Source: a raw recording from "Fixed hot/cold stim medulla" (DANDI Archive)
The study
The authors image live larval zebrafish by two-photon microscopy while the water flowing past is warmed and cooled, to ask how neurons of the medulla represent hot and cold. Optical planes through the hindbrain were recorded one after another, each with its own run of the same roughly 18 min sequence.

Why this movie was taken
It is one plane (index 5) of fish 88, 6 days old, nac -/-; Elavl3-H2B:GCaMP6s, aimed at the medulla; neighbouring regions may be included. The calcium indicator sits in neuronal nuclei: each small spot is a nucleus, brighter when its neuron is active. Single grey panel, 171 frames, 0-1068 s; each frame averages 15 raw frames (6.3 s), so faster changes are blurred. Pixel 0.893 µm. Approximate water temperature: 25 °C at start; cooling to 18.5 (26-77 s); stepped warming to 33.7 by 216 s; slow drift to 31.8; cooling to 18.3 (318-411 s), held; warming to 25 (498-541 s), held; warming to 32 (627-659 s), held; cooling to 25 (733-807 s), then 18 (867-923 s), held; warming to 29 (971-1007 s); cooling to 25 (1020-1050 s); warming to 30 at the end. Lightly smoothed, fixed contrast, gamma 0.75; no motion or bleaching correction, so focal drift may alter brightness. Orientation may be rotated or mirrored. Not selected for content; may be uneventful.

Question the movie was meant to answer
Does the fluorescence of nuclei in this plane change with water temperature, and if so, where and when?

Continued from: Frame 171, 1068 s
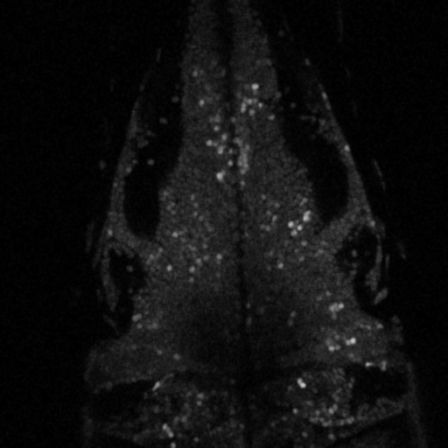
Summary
In this 6-day-old larva, hindbrain neurons turn temperature signals, probably delivered by trigeminal and other skin afferents, into two largely separate activity patterns reported by nuclear GCaMP6s. At 0 s most neurons are quiet. Cooling first recruits lateral-strip and rostrolateral neurons on both sides, then medial and caudal ones, at about 31-75, 352-421 and 873-924 s. This activity collapses on rewarming (82-101 s) and decays more slowly during constant cold (427-490, 930-971 s), with rewarming removing the rest (503-521, 974-993 s). Most cells seem to need falling temperature within a permissive range, or they adapt, as low-threshold cold afferents do in mammals (PMC7025288).

Heat near 32-34 °C instead keeps clusters along both outer medullary margins active (214-320, 678-760 s), while warming to 25-30 °C does little. The same clusters join brief bursts with much of the medulla at 132, 264-276, 320, 547, 622, 672, 722 and 999 s, at temperatures from 24 to 33 °C. These look like swims or struggles, but no movement was recorded. The caudal midline columns are often active whatever the temperature, and cooling modulates them.

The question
Yes: nuclear fluorescence changes with temperature, and the movie shows this clearly for populations but only partly for single neurons. Cold-associated activity fills the lateral strips, rostrolateral edges and then medial and caudal medulla (50-75, 364-421, 880-924 s; still evident at 955 s). Heat-associated activity concentrates at both outer medullary margins (239-302, 697-760 s). Depth drift is itself tied to temperature, because each warming moves the tissue by a few micrometres, so repetition alone cannot exclude it. Both patterns nevertheless remain when frames of similar depth are compared, and neighbours stay dim, which argues against drift, bleaching or a uniform indicator effect. Depth shifts, for example before 101, 220, 547 and 1011 s, prevent secure tracking of individual cells. One fish and one plane cannot fully separate temperature, its rate of change, adaptation, and swimming or arousal.

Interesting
Cold recruitment has a repeatable order, lateral before medial and caudal. Lateral neurons may receive afferent input and pass it inward, or medial cells may have colder thresholds. I am fairly confident of the order, not the cause. Cooling steps of different depth and speed, plus ablation of the trigeminal ganglion or lateral neurons, would separate these.

The same lateral neurons start at different temperatures: within seconds of cooling from 25 °C, but only after about 30 s when cooling from 32 °C, when the water is still 26-29 °C (352, 766-792 s). Cooling from 29 to 25 °C in 30 s gives no response (1049 s). Recent heat, duration of descent or fatigue could set this gain. Confidence is moderate. Identical coolings after varied thermal histories, with drift-corrected volumetric imaging, would test it.

The heat-active margins are also the most strongly recruited cells in the burst at 999 s. They may command swimming that heat makes more frequent, or carry heat and movement signals separately. The regional brightness roughly doubles, so smearing alone is unlikely to explain it; a comparable burst occurs in another larva at the same point of the sequence. Tail recording, faster imaging and a calcium-insensitive nuclear marker would decide.

